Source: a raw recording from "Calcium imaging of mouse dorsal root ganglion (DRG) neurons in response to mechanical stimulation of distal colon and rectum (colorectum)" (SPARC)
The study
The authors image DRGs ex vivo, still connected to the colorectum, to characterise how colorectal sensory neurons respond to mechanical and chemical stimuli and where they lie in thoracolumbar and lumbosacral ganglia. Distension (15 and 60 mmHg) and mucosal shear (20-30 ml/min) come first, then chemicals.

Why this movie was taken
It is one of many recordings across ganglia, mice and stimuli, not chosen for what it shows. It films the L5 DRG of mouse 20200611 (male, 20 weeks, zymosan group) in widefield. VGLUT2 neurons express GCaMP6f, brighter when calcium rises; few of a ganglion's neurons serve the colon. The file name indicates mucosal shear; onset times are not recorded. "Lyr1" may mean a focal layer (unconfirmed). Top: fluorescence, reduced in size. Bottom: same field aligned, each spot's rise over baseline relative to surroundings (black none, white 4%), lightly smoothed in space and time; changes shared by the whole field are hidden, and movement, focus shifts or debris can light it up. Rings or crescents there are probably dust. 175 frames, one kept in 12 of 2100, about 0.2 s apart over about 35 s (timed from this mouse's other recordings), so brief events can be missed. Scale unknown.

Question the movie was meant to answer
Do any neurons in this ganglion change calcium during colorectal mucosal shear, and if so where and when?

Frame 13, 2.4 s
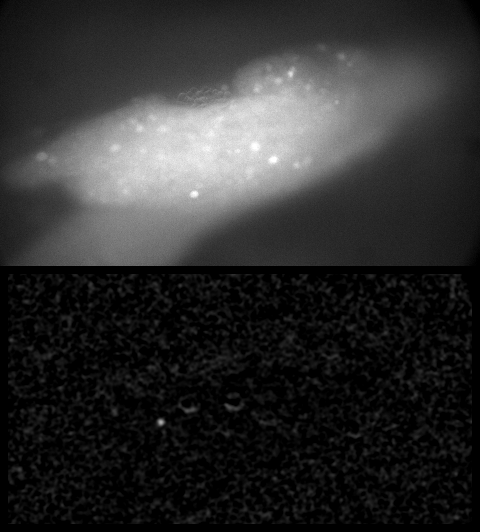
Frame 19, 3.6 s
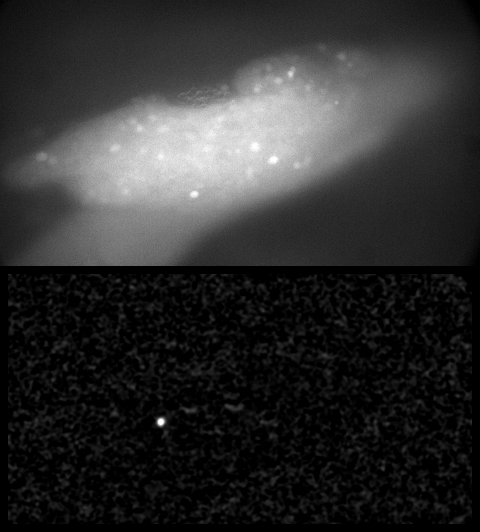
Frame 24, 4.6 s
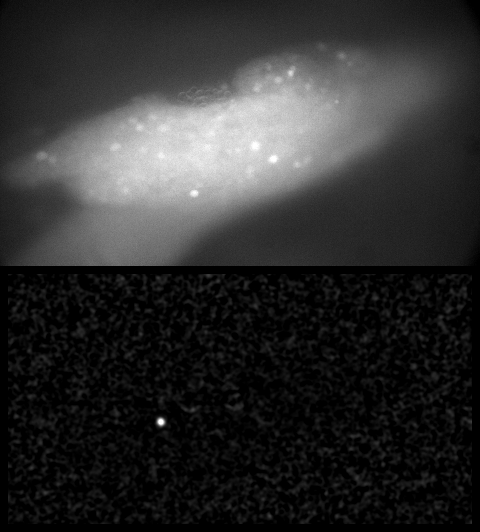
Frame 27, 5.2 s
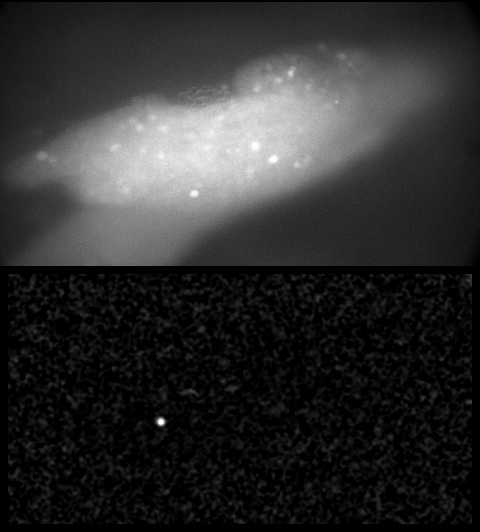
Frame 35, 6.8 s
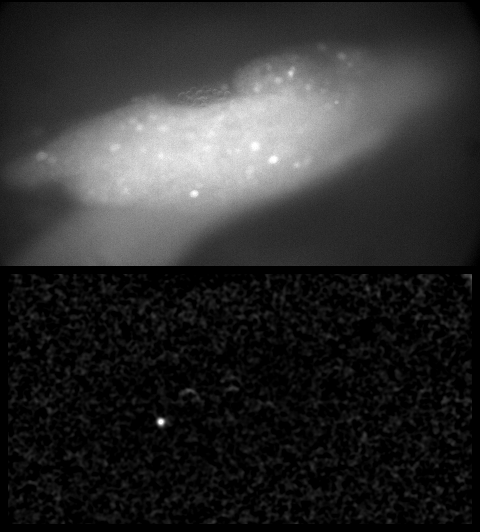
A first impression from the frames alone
Slow, nearly even calcium recovery in one neuron, about 23 s from onset to rest. Seen: the soma is absent from the change map at 1.8 s, appears by 2.4 s and is saturated by about 3 s. It dims gradually from about 8 s, is faint at 20-22 s and is lost by about 26 s, with no upward step. The notes put the peak at about 9% and half-peak near 16 s, so the fall is close to a straight line, not fast then slow. Established: GCaMP6f unbinds calcium in about a second or less, so the sensor cannot set this tail. Inference: the pumps may be limited by a slow mitochondrial leak, or firing may thin out gradually. A rate-limited, zero-order-like recovery in a colonic-preparation DRG soma would be informative about calcium handling, possibly altered after zymosan.

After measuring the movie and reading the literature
One sensory neuron's calcium recovers slowly, without spike-like steps
In a mouse sensory ganglion, one nerve cell body brightened within about a second, apparently before the gut stimulus began, then took about 24 seconds to recover along a shouldered slope without visible spikes, a shape already known in such neurons; the cause was not tested.

What could not be tested comes first: there are no spike recordings, blockers, valve times or full-rate frames, so cause and mechanism are open.

What is seen: one dim L5 soma fills with calcium in under a second and empties over about 24 s. The unclipped fluorescence rises from 10 to 90% between 2.06 and 2.94 s, plateaus at +7.8%, reaches half at 17.9 s and a tenth at 26.4 s, then rests within 0.3% of its start. Movement is sub-pixel, and cutting the debris frames leaves the result. An exponential to rest fails (rmse 0.785 against 0.36 noise). A line does well (0.413) and shouldered curves better (0.393, 0.370). The slope varies, so this is not literal zero-order recovery.

How common is it? Of six fitted events with a filmed fall, two are slow: this soma and another L5 soma in Lyr2_2d, which does not follow tissue motion. Four fall with midpoints of 1.5-2.8 s. Slow recovery is thus the minority, and one ganglion of one mouse supplies both cases.

Was it shear-evoked? Probably not. Steps of motion occur near 5 and 27 s in all three shear movies, including another mouse. If they mark flow, this soma began over 2 s early and ignored both edges. Against this, one S1 soma also starts rising at about 3.4-4.0 s, ahead of its motion step, so motion may lag flow.

What holds calcium up? Sensor kinetics alone are unlikely, because GCaMP6f here usually recovers in 1-2 s. Slow clearance predicts a smooth tail; thinning firing predicts texture. Scatter equals noise. Simulation excludes irregular firing with unit spikes of 0.3% or more and regular firing with 2% or more, but not smaller regular spikes. Several fast events also score slightly better with a non-exponential curve, so a shoulder is weak evidence for clearance. I put clearance at 48% and firing at 42%. Two overlapping cells remain possible, since the late spot is broader and 0.7 px displaced.

The shape is known. Shoulders on the falling limb in sensory neurons are attributed to mitochondrial buffering (PMC3481352), and trains over 50 spikes give decay plateaus in DRG neurons with GCaMP6s (PMC6709205). Spontaneous DRG activity is established in inflamed mice (PMC11017743). The source passages I read do not describe this event, and the paper's 0.3-5 Hz shear filter would remove the tail. Only the setting is new. Nothing ties it to zymosan. The practical lesson is modest: a slow event in this dataset need not be stimulus-driven.

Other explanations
A. Ongoing firing that thins out (about 42%). Simulation: Poisson firing with unit spikes of 0.3% or more is excluded (scatter >=0.47 against 0.355). Regular firing with 2-3.5% units is excluded, and with 1% the observed scatter is just below the simulated range. Regular firing with units of 0.6% or less fits, as does Poisson at 0.1%. Source single spikes exceed 3.5%, but this cell's unit size is unknown and may be diluted by out-of-focus light.
B. Sensor kinetics alone (under 3%): signals return in 1-2 s in this preparation, and four events in these movies fall with a midpoint of ~1.5-2.8 s.
C. Motion, focus, debris, bleaching or clipping (about 3%): see controls. A bright soma at (159,41) does follow dust motion (correlation of changes 0.76) and serves as a positive control; the second slow soma does not (-0.18).
D. Two overlapping cells summed in widefield (about 4%): could make a shoulder; not excluded.
E. Shear-evoked onset (about 30% as trigger; compatible with any tail mechanism).
F. Literal zero-order pumping: not favoured, because the slope varies and shouldered curves fit better.

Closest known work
NEAREST: PMC3481352 (opened, passages). Dissociated sensory neurons; traces with a shoulder or plateau on the descending limb were excluded as mitochondrial buffering (with the amplitude limit, 25% of neurons excluded). Same: shape and cell type. Differs: high-K+ stimulus, isolated cells. Left as new: only the setting, an intact ganglion with the colon attached and no evident trigger, in two cells.
PMC6709205 (opened, passages): L5 DRG parvalbumin neurons ex vivo, GCaMP6s; trains above 50 spikes gave a decay plateau; pump block lengthened decay. Differs: evoked, other class, slower sensor.
PMC11017743 (opened, passages): spontaneous DRG activity by GCaMP6s in inflamed mice, blocked by lidocaine. Differs: in vivo, paw or joint; passages read do not analyse decay shape.
PMC6513768 (opened): same group's GCaMP6f preparation, return in 1-2 s; 0.9% of colorectal afferents in L5, all high-threshold muscular.
PMC7991386 (opened): source method paper, above.
PMC7961361 (not opened; abstract only): DRG explant GCaMP3 with NGF.

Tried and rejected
Change-map shape: clipped at 4%, replaced by top-panel traces. First model fits used the wrong column and are void; redone in a check. Lyr1_2d soma as the same cell: rejected, 11 px away after alignment and the main position stays flat there. Main soma answering distension in Lyr2_2d: weak (+1.5%, top 1.7% of control positions) and absent in Lyr1_2d; not claimed. Bright soma at (159,41): motion. S1 spot at (151,171): drops at the motion step, not counted.
Sampling: frames were skipped, not averaged, so a 1-2 s transient is still sampled about 5-10 times at 0.2 s; briefer events can be missed. Spatial reduction and widefield light dilute amplitude and could merge cells. The bottom map's smoothing and white limit could mislead about plateau and slope, but the unsmoothed top panel gives the same slow fall. Excerpting cannot create the fall, though it limits spike detection.

